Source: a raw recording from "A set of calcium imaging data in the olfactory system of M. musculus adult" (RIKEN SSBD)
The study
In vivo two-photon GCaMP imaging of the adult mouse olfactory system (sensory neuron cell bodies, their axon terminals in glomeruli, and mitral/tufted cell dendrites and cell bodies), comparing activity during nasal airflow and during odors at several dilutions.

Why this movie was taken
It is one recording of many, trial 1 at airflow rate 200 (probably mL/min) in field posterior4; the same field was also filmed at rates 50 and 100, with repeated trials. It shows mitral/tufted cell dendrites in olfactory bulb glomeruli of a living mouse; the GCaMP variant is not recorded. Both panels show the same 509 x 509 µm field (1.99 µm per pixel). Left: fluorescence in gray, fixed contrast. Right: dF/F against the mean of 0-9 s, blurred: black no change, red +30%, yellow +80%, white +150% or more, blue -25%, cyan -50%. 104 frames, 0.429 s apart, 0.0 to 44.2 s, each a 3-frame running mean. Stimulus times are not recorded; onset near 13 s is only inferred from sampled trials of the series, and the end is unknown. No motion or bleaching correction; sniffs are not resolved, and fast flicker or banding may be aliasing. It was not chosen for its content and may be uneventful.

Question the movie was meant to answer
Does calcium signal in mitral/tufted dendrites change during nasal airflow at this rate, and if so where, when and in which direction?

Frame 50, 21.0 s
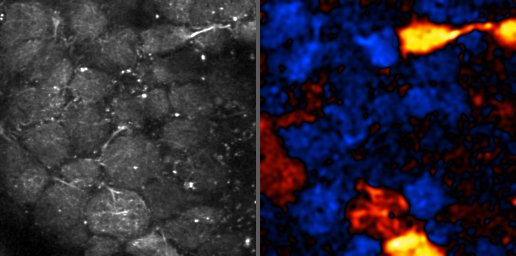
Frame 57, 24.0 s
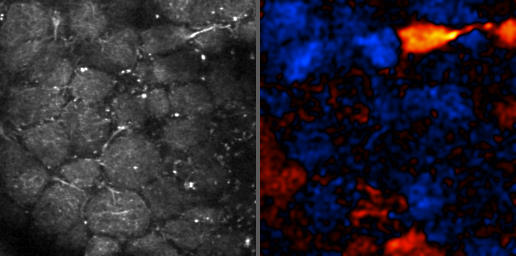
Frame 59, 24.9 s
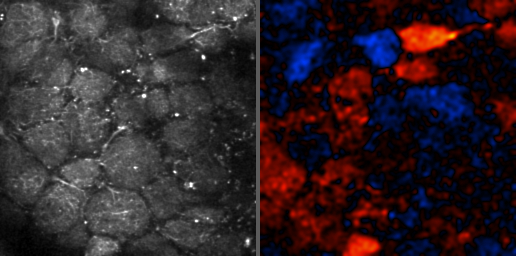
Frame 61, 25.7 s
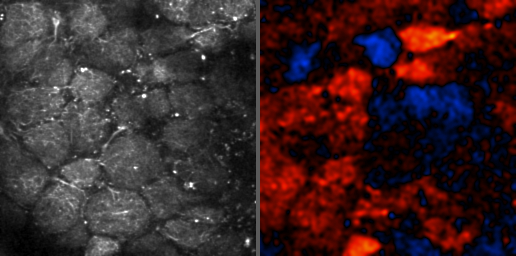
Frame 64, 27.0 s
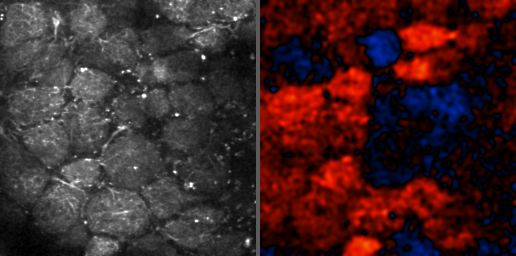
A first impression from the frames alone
The most compact off-responses abut the two strongest airflow-driven glomeruli. In the frames, the lower-edge companion is below its mean during airflow and rises to about +35% (notes) within about a frame or two of the main lower-edge glomerulus collapsing. The small territory below the wedge, also low early in airflow, rises at the same time. Each borders one of the strongest, longest-lasting responders. The inference is that strong tufts impose local inhibition through periglomerular or short-axon cells and that its release causes rebound. The wedge complicates this because it is still well raised when its neighbour rises. Only two pairs are visible, so the spatial rule is tentative.

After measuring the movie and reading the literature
Off-responses ignore when the strong neighbours stop
When air stops flowing through a mouse's nose, two small smell-processing units beside very active ones light up in all six films of one field, and in the clearest film one of them did so about six seconds after its active neighbour had gone quiet, so that neighbour's silencing is probably not the trigger.

The tests that would settle the cause could not be run: no stimulus or breathing trace, no sensory-terminal film, no inhibition block, and only one movie each at rates 50 and 100, all from one field. What follows separates two timings; it does not identify a mechanism.

The first reader saw two compact off-responses, each beside a very strong airflow-driven glomerulus, and inferred release from inhibition imposed by those neighbours. The off-responses are real: both rise at offset in 6 of 6 movies and under every region placement tried. In the main movie the lower-edge companion goes from -0.21 to +0.55 while its neighbour falls from 1.48 to baseline; the territory below the wedge goes from -0.11 to +0.43 while the wedge is still +0.82. Drift and baseline fluctuation are far too small to explain this.

The rate series then separates neighbour collapse from flow end. At rates 100 and 50 the strong lower-edge glomerulus collapses by about 16 s. The companion does not move then (-0.02, -0.03), but rises at 24.2 s by 0.75 and 0.89, at least as much as in most rate-200 trials (0.56-0.78). The cleanest case is rate 50: no pixel within 130 um falls appreciably as the companion rises, and it was hardly suppressed beforehand. Below the wedge, rate 100 is equally clean.

Some measurements go the other way. At rate 100 a second adjacent glomerulus falls as the companion rises, so that movie alone does not exclude neighbour release. At rate 50 a small patch of the wedge falls, and the below-wedge response is weaker. Glomeruli within about 100 um average higher off levels, 0.19 against 0.10, p=0.08. The companion lies at the image edge, so an unseen neighbour is possible.

Distance does not predict off level (rho -0.06, n=29). Of 8 glomeruli with off levels above 0.1 in all six movies, 5 are more than 100 um from either strong responder.

The best reading, about 75%, is a glomerulus-specific response to the end of airflow, inferred near 23.5 s at every rate. Own sensory input, broad inhibition released at flow end, or interneurons driven directly by sensory axons remain untested alternatives within it.

Averaging blurs timing by about 0.4 s, far less than the eight-second separation at rates 50 and 100, but a single optical plane hides sources outside it. Odour OFF and rebound responses are known in juxtaglomerular neurons, so this is a new case of a known kind. The likely source paper could not be read.

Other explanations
(a) Release from inhibition imposed by the adjacent strong tufts (first reader), about 10%. For: adjacency, coincidence in 4/4 rate-200 movies, weak near/far trend (p=0.08), the other adjacent glomerulus falling at rate 100. Against: early collapse without a rise (2/2), a rise with no falling pixel within 130 um at rate 50, no distance correlation.

(b) Interneurons around the pair driven directly by sensory axons that may fire until flow stops, about 20%. For: fits the timing at all rates. Against: no distance correlation. Untested.

(c) Broad or scattered inhibition released at flow end, with rebound, about 27%. For: many glomeruli dip and then rise. Against: the companion at rate 50 rises most with almost no dip. Untested.

(d) The off glomeruli's own sensory input rises at flow end (mechanical off, ambient odour or breathing returning), about 27%. For: glomerulus-specific, reproducible, needs no suppression. Untested: needs sensory-terminal films and a breathing trace.

(e) Motion, bleed-through, averaging or display artefact, about 3%. Against: shift at most 0.5 px; 18 ROI variants agree in 6/6 movies; the 3-frame mean blurs timing by about 0.4 s, against a dissociation of about 8 s between neighbour collapse and companion rise. The right-panel colours were not used for measurement. A single optical plane cannot exclude sources above, below or outside the field.

Remainder about 13%: a mixture or an unlisted cause, including an unseen neighbour outside the field.

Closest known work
Nearest, PMC3578271 (passages opened): juxtaglomerular neurons show odour OFF responses whose latency follows stimulus duration, and 4 of 7 odour-inhibited neurons show rebound firing. Same: offset-locked rise and rebound after inhibition. Left as new: airflow instead of odour, M/T dendrites in two named glomeruli over three flow rates, and a dissociation from the neighbour's collapse.

PMC6397952 (passages opened): a subset of M/T cells respond to concentration decrements. Differs: odour steps at constant total flow.

PMC6367436 (passages opened): strong lateral inhibition is scarce and scattered, with a rate roughly constant up to 1 mm. Same: no nearest-neighbour bias. Differs: optogenetic mapping of spiking.

PMC3610170 (passages opened): sniff bursts can give apparent odour-offset responses in awake mice. Differs: ours repeat across trials, with unknown breathing.

PMC11908152 (passages opened): M/T glomerular suppression linked to excitation. Differs: odour concentration.

PMC13116878 (passages opened): cites airflow-driven responses in about 50% of glomeruli for sensory axons and 80% for mitral dendrites. No off-response in the passages read.

PMC3027679 (passages opened): rat bulb and nasal flow rate. No off-response in the passages read.

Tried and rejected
Release by the main lower-edge tuft: not supported (early collapse without a rise 2/2).
Release by the large bottom glomerulus: rejected at rate 50, where it is still 0.53 at 24.5 s when the companion is at 0.62; not excluded at rate 100.
Release by the wedge: not supported at rate 100; a small local wedge fall remains at rate 50.
Distance rule: no correlation in 29 ROIs; near/far difference p=0.08. ROIs are hand-placed and from one field.
ROI placement, drift, repeated frames and baseline fluctuation: rejected. Peak saturation in the main lower-edge glomerulus is at most 3.9% of values and does not affect offset timing.
Could not be run: 50_3 and 100_4 (limit), other fields, sensory terminals, GABA block.
A check stopped on a script error after printing the traces used here; the rest was redone in a check.

